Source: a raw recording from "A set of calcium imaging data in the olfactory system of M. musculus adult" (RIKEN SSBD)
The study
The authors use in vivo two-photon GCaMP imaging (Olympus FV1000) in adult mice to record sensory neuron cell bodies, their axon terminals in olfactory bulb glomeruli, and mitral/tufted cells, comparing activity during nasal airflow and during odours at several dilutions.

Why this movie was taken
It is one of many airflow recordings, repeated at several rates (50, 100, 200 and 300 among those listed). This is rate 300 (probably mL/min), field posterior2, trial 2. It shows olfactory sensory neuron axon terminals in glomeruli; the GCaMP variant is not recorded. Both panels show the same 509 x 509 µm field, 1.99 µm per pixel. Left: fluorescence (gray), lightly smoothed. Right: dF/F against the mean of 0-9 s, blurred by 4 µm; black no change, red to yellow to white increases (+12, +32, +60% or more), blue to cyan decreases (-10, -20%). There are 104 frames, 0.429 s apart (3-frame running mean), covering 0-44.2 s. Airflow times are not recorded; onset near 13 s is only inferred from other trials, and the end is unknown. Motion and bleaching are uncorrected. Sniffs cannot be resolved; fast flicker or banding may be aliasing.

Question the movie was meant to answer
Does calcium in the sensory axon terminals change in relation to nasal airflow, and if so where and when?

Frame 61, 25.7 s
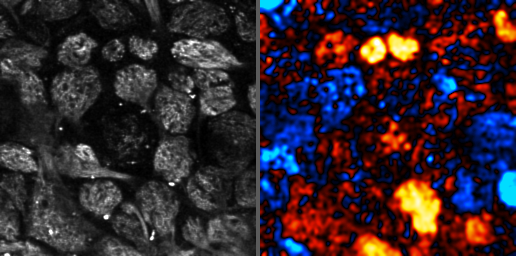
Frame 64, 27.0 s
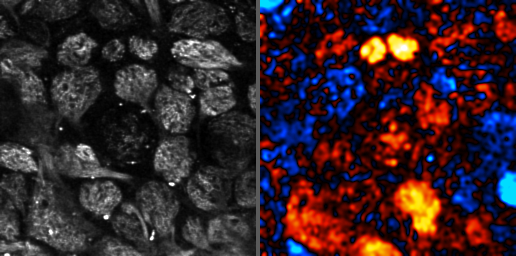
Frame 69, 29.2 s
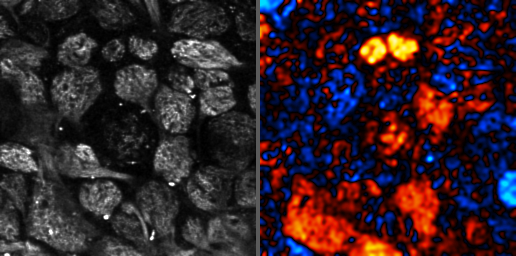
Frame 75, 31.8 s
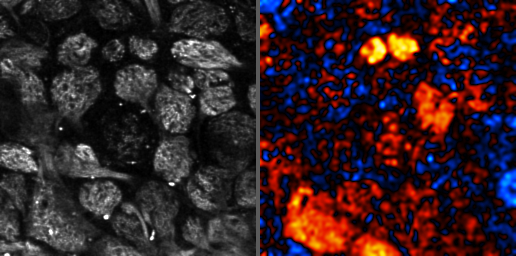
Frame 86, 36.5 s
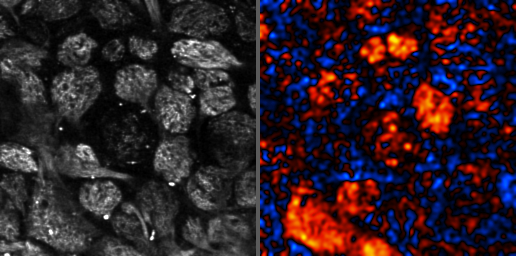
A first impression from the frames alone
Two early responders empty at the shared drop, then reload and stay raised for more than 10 s. Seen: both taper during the response and are low and patchy at 24.5-25.7 s. They refill across their outlines from 27 s to about 15-19% by 31-36 s, while the strongest responder decays to baseline. The right-of-centre one is still about 12% at 44.2 s. The notes report the same sequence in other trials at this rate. Inference: this resembles a delayed off-response in sensory input, from recovery of an adapted transduction cascade under residual drive, release of presynaptic inhibition, or slow desorption of odour from mucus. Simple calcium clearance cannot produce a second rise.

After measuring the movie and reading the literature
Some smell-nerve endings dip, then recover, after airflow
About one to two seconds after a presumed puff of air through a mouse's nose ends, calcium in two clusters of smell-nerve endings sinks and then climbs again over several seconds, and about a third to two thirds of the 30 clusters measured climb at the same time, mostly just back towards their resting level.

What cannot be settled comes first. No valve times, breathing trace or no-flow recording accompany these movies, so the cause is untested, and "flow ends near 24 s" is an inference from the strongest responder, which drops most steeply at 23.6-24.0 s in six of six movies.

The observation is sound. Sensory axon terminals report how hard the nose is driven. In the main movie the wedge-shaped glomerulus sinks to 10% above baseline at 24.5-26 s and regains 21% by 31-36 s; the one right of centre goes from 5% to 24% and is still at 19% at 40-44 s, while the strongest glomerulus decays to zero. The rise fills the outlines with stable position and texture. Running means blur timing and slow sampling could alias breathing, but neither would place the rise at the same moment in repeated trials. In five other movies of the field, each glomerulus rises in four, both together in three.

How special are they? I counted 30 glomeruli. A late rise occurs in 10-19 per movie, but a fall followed by a rise in only 0-7, most often in the right-hand one (five of six movies), the wedge and a weak left-hand responder (four each). My first view, that one dip is shared by the whole field, did not survive: one weak responder's time course explains much of the right-hand trace (R2 0.28-0.88), but two others do not, and it explains the wedge poorly. At the lowest rates, suppressed glomeruli reach their minimum at about 19-21 s, before the inferred offset, so they are depressed during flow rather than silenced after it.

My preferred account, at about 45%, is that flow adapts or depresses ongoing sensory activity, which then recovers; in the named pair the recovery crosses a slow raised plateau. It fits trial 300_1, where the right-hand glomerulus starts bright, falls 20% below its start and only returns to it. It does not explain raised endings: wedge five of six movies, right-hand four, and a left-edge glomerulus four, reaching 42-53% at the two lowest rates. An excitatory off-response, or returning breaths and room odour, are each about 20% likely.

The nearest paper opened, PMC6768483, shows airflow-driven increases and suppression in the same terminals; airflow-dependent resting activity (PMC13116878) and adaptation in the nose (PMC4585128) are also known. What remains is a slow time course in a few glomeruli of one animal. The probable source, Iwata et al. 2017, could not be read and may show it. Varied flow duration with breathing recorded would decide.

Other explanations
Main contribution; mutually exclusive shares that sum to about 100% with the 45% above.
(a) Excitatory off-response in selected receptor types: 20%. For: left-edge glomerulus climbs to +42% and +53% after about 24 s at rates 100 and 50 and ends raised in 4 of 6 movies; wedge ends raised in 5 of 6. Against: the left-edge glomerulus does not end raised by the threshold in 300_2 or 300_3; the right one does not in 300_1; late dF/F correlates -0.86 and -0.96 with baseline F (n=6, and baseline is also the divisor, so weak evidence).
(b) Breathing or room odour re-entering after forced flow: 20%. For: basal glomerular calcium depends on nasal airflow (PMC13116878). No trace to test it.
(c) Presynaptic inhibition and its release: 8%. Terminals alone cannot separate this from the nose.
(d) Blood volume: 4%. For: some dim areas fall 10-30% over the same seconds. Against: glomerular borders, neighbours without a dip, puncta change by a few percent.
(e) Slow odour desorption: 2%; gives a plateau but no trough.
(f) Motion, focus, bleaching or sampling: 1%. The 3-frame mean blurs timing by about 1.3 s; 2.3 Hz sampling could alias breathing into slow waves, but not at the same phase in repeated trials.

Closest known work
NEAREST OPENED: PMC6768483 (passages read). OMP-GCaMP6f sensory input in anaesthetised mice during clean airflow and vacuum switching. Same: flow-driven increases and mild dorsal suppression in sensory terminals; an odour-off amplitude is analysed. Differs: first-breath measures; no multi-second trough and late rise in the passages read. Left as new: only the slow post-flow time course in individual glomeruli, with cause unknown.
PMC13116878 (passages read): basal glomerular activity partly set by nasal airflow and spontaneous sensory firing. Differs: awake mice, neuronal Twitch-2B, no post-flow dip in the passages read.
PMC4585128 (passages read): habituation after 30 s odour reflects adaptation in the nose. Differs: tested by later odour responses.
PMC3578271 (passages read): offset-locked OFF and inhibited responses, confirmed by varying odour duration. Differs: juxtaglomerular interneurons, odour.
PMC7335155 (passages read): antagonism in sensory neurons; nothing on flow offset. PMC12506969: airflow discrimination; nothing on terminals after offset in the passages read. PMC9352350, PMC9354957, PMC8270923: nothing matching. PMC6596515 (Wu et al. 2017, airflow patterns in the bulb) could not be opened. Inagaki et al. 2020 known only from a reference list.

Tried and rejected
Drift or focus shift (drift at most 0.25 px; texture kept). Bleaching (cannot rise). Simple clearance for the right glomerulus (R2 below zero in 5 of 6). My first claim, that the dip and recovery are shared by the whole field, was tested by counting and rejected: V in 0-7 of 30, and two other weak responders do not carry it. The idea that the named pair are the only ones that rise was also rejected (10-19 of 30 rise). My first claim that both repeat in 5 of 5 was narrowed to 3 of 5 under a fixed threshold. Surround subtraction was uninformative for the wedge, whose surround is nearly as bright; for the right glomerulus it kept the trough and rise. 50_3 aligns least well (r=0.87) and falls field-wide after about 37 s, so its last seconds were not used. ROI boxes are hand-placed and thresholds arbitrary; counts would shift with others.

